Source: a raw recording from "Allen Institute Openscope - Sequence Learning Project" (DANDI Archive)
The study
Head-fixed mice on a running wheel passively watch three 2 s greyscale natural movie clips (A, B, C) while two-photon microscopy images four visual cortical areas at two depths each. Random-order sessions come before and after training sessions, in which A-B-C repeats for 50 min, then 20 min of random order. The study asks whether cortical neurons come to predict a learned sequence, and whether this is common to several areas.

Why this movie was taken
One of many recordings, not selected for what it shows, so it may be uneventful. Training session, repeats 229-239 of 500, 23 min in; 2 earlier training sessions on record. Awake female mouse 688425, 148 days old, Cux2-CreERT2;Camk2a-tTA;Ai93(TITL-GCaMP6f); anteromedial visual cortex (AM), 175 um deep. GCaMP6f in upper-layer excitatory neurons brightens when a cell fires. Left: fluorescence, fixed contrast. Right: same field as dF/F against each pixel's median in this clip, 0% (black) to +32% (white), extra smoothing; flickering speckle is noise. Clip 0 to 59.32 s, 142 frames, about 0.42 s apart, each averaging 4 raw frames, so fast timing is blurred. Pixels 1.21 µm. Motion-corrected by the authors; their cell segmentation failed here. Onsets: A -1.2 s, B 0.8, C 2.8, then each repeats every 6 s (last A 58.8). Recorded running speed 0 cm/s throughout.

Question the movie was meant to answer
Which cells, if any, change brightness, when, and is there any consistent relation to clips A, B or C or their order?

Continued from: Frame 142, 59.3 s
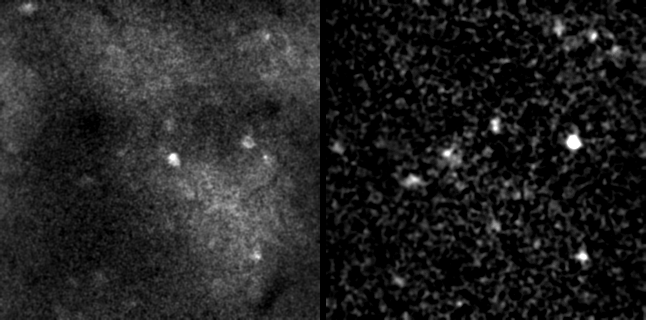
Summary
Excitatory layer 2/3 neurons in AM combine input from V1, other visual areas and thalamus, and GCaMP6f reports the calcium that enters when they fire. Most stayed silent here, while small groups fired in turn as the stationary mouse saw A-B-C. An upper-right neuron fired in all eleven A's, mostly 0.4-1.5 s after onset. Its lower-right neighbour joined in most, usually later, and a third source followed at the A-B boundary in four cycles (0.8, 6.7, 36.6, 54.7 s). An upper-centre neuron fired late in B in nine of ten cycles (weakly at 44.6 s, absent near 38.5 s), with its lower partner often following as C began. Two left-edge neurons fired at separate times in B. A compact corner source was active in eight of ten C's, and a neuron right of the central soma in six (strongly at 9.7, 21.9 and 57.6 s). The bright central soma itself fired late in A at 12.2, 36.2 and 54.3 s, with its dendrites faintly visible.

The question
The movie answers this largely: several cells change brightness at consistent clip phases. The A cell was quiet before each A whose start was recorded, favouring image-driven input over anticipation; 29.4 s shows it active, 45.0 and 58.9 s quiet. Late-B cells (8.4, 32.4-32.8, 56.4-56.8 s) and C cells (21.9, 57.6 s) are also clip-locked but less reliable. Order cannot be tested within this movie. In a random-order recording of the same field the next day, the matching A cell fired in all seven A's and the matching C cell in all eleven C's, whichever clip or grey came before. These responses therefore do not need the learned order.

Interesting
1. In that random-order recording, the upper late-B and left-edge neurons fired strongly in both B's that followed A, but weakly or not at all in five B's after C, B or grey, while the lower left-edge source did roughly the reverse. Learned order, adaptation or lingering A input could explain this; confidence is low with two A-B pairs. Many A-B pairs before and after training would separate them.

2. Late in A, firing passed from the A cell to its neighbour, then to the third source (5.5-6.7, 36.2-37.4, 53.9-55.5 s). The cells may prefer successive images or excite one another; confidence in the order is good. Faster imaging with shuffled movie frames, then single-cell photostimulation, could separate these.

3. A corner dendrite's branches brightened together at 3.8 and 34.1 s, apart from the compact corner source. Back-propagating spikes or a local dendritic event could explain this. Imaging its soma and branches together would test it.

4. Scattered cells rose with a 3-7% field-wide lift at 8.0, 21.9 and 58.9-59.3 s, without visible tissue shift. Some recurred at A onset (5.0, 41.2, 47.1 s), so shared input or arousal is likelier than movement. Pupil video and a structural red marker would help.

